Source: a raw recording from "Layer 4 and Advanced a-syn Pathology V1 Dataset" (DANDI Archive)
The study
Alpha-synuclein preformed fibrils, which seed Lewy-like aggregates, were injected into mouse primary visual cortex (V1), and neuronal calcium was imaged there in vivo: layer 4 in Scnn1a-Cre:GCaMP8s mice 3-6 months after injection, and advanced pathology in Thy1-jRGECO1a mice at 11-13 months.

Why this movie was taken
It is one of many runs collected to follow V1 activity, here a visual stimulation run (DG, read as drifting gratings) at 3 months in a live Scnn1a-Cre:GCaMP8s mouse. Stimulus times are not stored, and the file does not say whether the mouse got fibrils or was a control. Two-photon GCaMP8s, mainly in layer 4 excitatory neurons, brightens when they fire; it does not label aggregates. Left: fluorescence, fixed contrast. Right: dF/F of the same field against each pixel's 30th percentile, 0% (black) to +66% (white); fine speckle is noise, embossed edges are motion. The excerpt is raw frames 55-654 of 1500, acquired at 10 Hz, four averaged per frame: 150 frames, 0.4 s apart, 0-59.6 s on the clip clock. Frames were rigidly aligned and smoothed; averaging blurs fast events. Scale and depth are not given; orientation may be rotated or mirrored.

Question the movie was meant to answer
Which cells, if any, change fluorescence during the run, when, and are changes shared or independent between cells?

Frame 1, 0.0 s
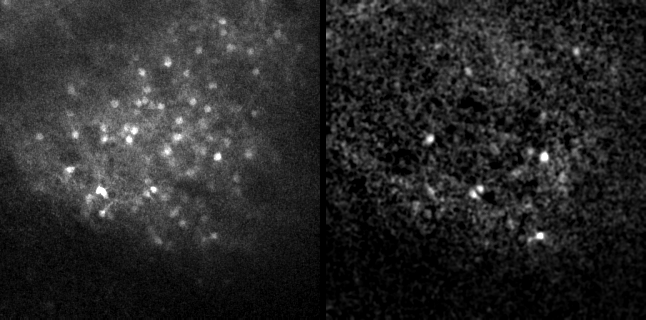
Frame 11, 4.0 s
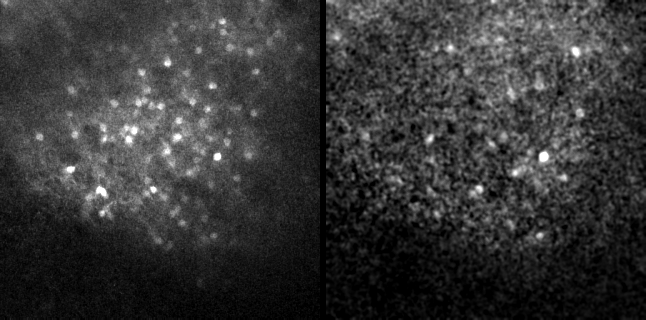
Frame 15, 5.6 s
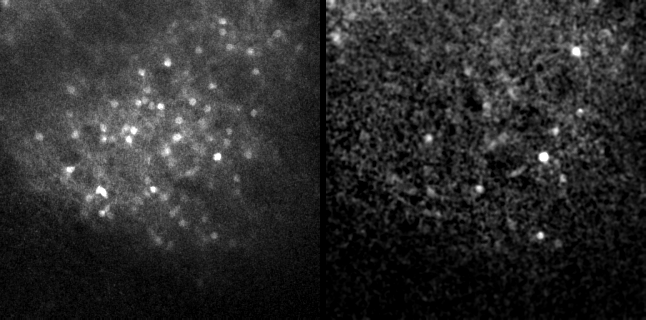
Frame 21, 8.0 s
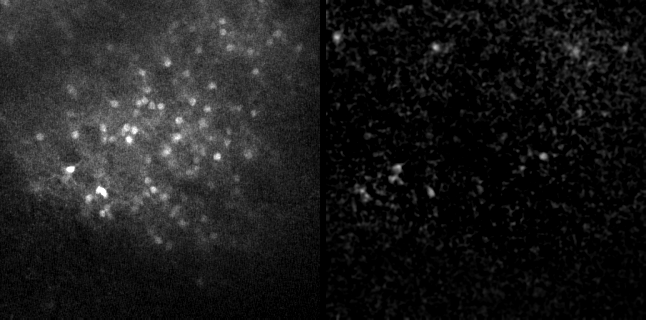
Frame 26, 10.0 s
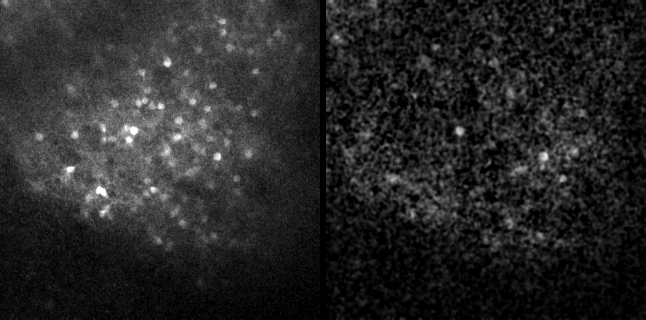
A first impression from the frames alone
The same neurons return after about 30-45 quiet seconds: the closing set partly repeats the opening set. Matching positions across the sheets links cells that the notes treated separately. The neuron persistently active at 0-7.6 s is the 'far-side' cell of 10-19 s, and it returns at 50.4-50.8 s. The far-edge cell that peaks near 3.2 s also peaks near 13 s and is the 'edge soma' of 51.6 s. The lower-flank cell active at 54-59.6 s is the lower cell active at 0-6.8 s. The upper-edge cell of 21-25 s returns at 54-59.6 s. A central-group cell seen between 10 and 23 s returns at 50.8 and 54.4 s. Between about 28 and 49 s most of these are quiet, and a different central cell and an upper-field cell dominate. This corrects the summary's statement that the final set was mostly new, and suggests slow recurrence of an ensemble. Repeated stimulus conditions, a brain-state change, or focus drifting away and back are all possible causes (inference).

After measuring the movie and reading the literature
Same cells fire again, but no returning group shown
A few brain cells active early in a one-minute recording became active again near the end, but about as many as chance predicts and not all together, so a returning group is not shown, although a group of about five cells or fewer could have been missed.

The test that the ensemble claim needs came out without support: across 127 segmented somata the opening and closing population patterns are unrelated (r=0.04, p=0.31), and in 27 combinations of neuropil weight and window r stays between -0.02 and 0.13. Two other needed tests, against stimulus order and against running or pupil, cannot be run because neither is stored.

The cell matching is good. In 5 of 5 named cells, early and late difference images fall on the same soma within about 1.6 px. Four return at peak dF/F 0.31-0.50, several times the frame noise. But two of the five also rise near 34-35 s, within the supposed silence, and two of the strongest opening cells never return.

Does the closing set partly repeat? Literally yes: of 22 closing cells above dF/F 0.25, 8 had been active in the first 28 s, against 6.2 expected; 14 are new. That is chance. The figure kindest to the finding is 7 early-quiet-late cells against 4.1 expected (p=0.069), not seen at the other three thresholds. Long gaps between events occur in 14 cells, as in shifted traces (14.5). The returns are staggered: late in the movie the far-side cell runs opposite to the lower and upper cells, though those two rise together (r=0.70). The strongest resemblance, 20-24 s with 52-60 s (r=0.40), rests largely on two cells and is no better than the best of 120 window pairs in shifted traces (p=0.55).

The negative has limits. Planted replays were detected in 85-100% of trials with 10-14 cells, 72% with 7, 42% with 5 and 20% with 3; the overlap count was weaker still. A return of about five cells or fewer is not excluded.

Focus is unlikely: residual shifts stay under half a pixel and static structure is most unlike between opening and closing, though the upper-edge cell correlates -0.43 with focus match. Averaging cannot produce such returns, but taking 60 of 150 s makes opening and closing arbitrary.

A 4-s rhythm is the leading frequency in 5 of 5 grating recordings and third in the one spontaneous recording. I infer that it is the stimulus cycle; it is not logged. The best explanation (about 78%) is cells active intermittently and individually over repeated trials.

None of five other movies shows closing resembling opening. The nearest opened paper, PMC8376248, already reports V1 ensembles recurring beyond shifted traces; with recurrence at chance here, nothing new remains. No source paper was found.

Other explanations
1. Same stimulus condition returning. For: 4-s rhythm in 5 of 5 grating runs; some trial pairs beat trial shuffles (0.30, 0.21, 0.18 vs 95% levels 0.20, 0.15, 0.12). Against: best pairs start at 30 and 38, 14 and 46, 2 and 26 s; no lag stands out (p=0.25; 48 s r=-0.05); first two vs last three trials -0.13 to 0.14; far and edge are not clearly 4-s locked. Not testable without stimulus order. For single cells about 25% (compatible with the best explanation); for a set about 8%.
2. Slow brain state switching one ensemble. For: adjacent times resemble each other in blocks (0-11, 27-48 s). Against: no return to the opening pattern, staggered returns. No pupil or running data, so untested. About 7%.
3. Focus or motion away and back. For: the upper-edge cell correlates -0.43 with focus match (far -0.13, edge -0.08, lower -0.17, central -0.08), and shift correlates up to 0.37 with the far cell. Against: residual shift at most 0.45 px; static structure 0.965-0.989 between windows, closing least like opening. About 4%.
4. Neuropil or shared brightness (+/-10% field-wide). Same result at weights 0, 0.7, 1.0; does not make somatic footprints. About 3%.
5. Wrong cells joined: excluded for 5 of 5.

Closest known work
Nearest, PMC8376248 (opened, passages): mouse V1 layer 2/3 ensembles recur within and across sessions beyond circularly shifted traces. Same: two-photon V1, test against shifted traces. Differs: layer 2/3, five-minute sessions, ensembles exceed chance; here no excess was found in 60 s. Nothing new is left once recurrence is at chance.
PMC7092962 (opened, passages): about 90% of layer 4 V1 neurons respond to drifting gratings, so different cells answering different trials is expected; no recurrence test.
PMC8643497 (opened, passages): fibril-seeded mice, somatosensory layer 2/3, raised activity and whisking-related correlation; different area, layer, injection and time; our file does not state the injection.
PMC8397750 (not opened; abstract): V1 responses to repeated movies are sparse episodes with unstable gain; a lead only.
PMC11015011 (not opened; abstract): background only.

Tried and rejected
- Mean similarity over lags 25-50 s and best 4-s block beyond 20 s: no excess in the main movie, but both missed the planted replay, so not evidence. The block test gave p=0.007 and 0.003 in other6 and other2 (36 and 29 active cells); with a failed control I do not interpret these.
- Overlap counts: kept as description; weak test.
- Circular-shift null for opening vs closing: wrap-around puts the two windows next to each other and lifts the null (mean r about 0.2-0.35). Replaced by permuting cell identity. Under that biased null some opening vs 8-20 s values were high (p=0.014), as expected for neighbouring times.
- Trial lag 32 s: r=0.03, uncorrected p=0.04; all lags p=0.25.
- Light leak for the 4-s rhythm: in counts ten times smaller in the darkest pixels in the main movie (0.31 vs 3.21), but as a fraction of brightness it is similar (2.8% vs 4.2%), so a small leak or scatter is not excluded.
- Raw data handling: averaging four frames and smoothing blur events over 0.4 s and cannot create returns 30-45 s apart. The excerpt matters more: 60 of 150 s makes 'opening' and 'closing' arbitrary and sets the apparent lag. The right panel's per-pixel 30th-percentile baseline makes long-active cells look quiet in the middle; I used the left panel, but with the same percentile baseline. Display clipping affects 5 of 127 cells.

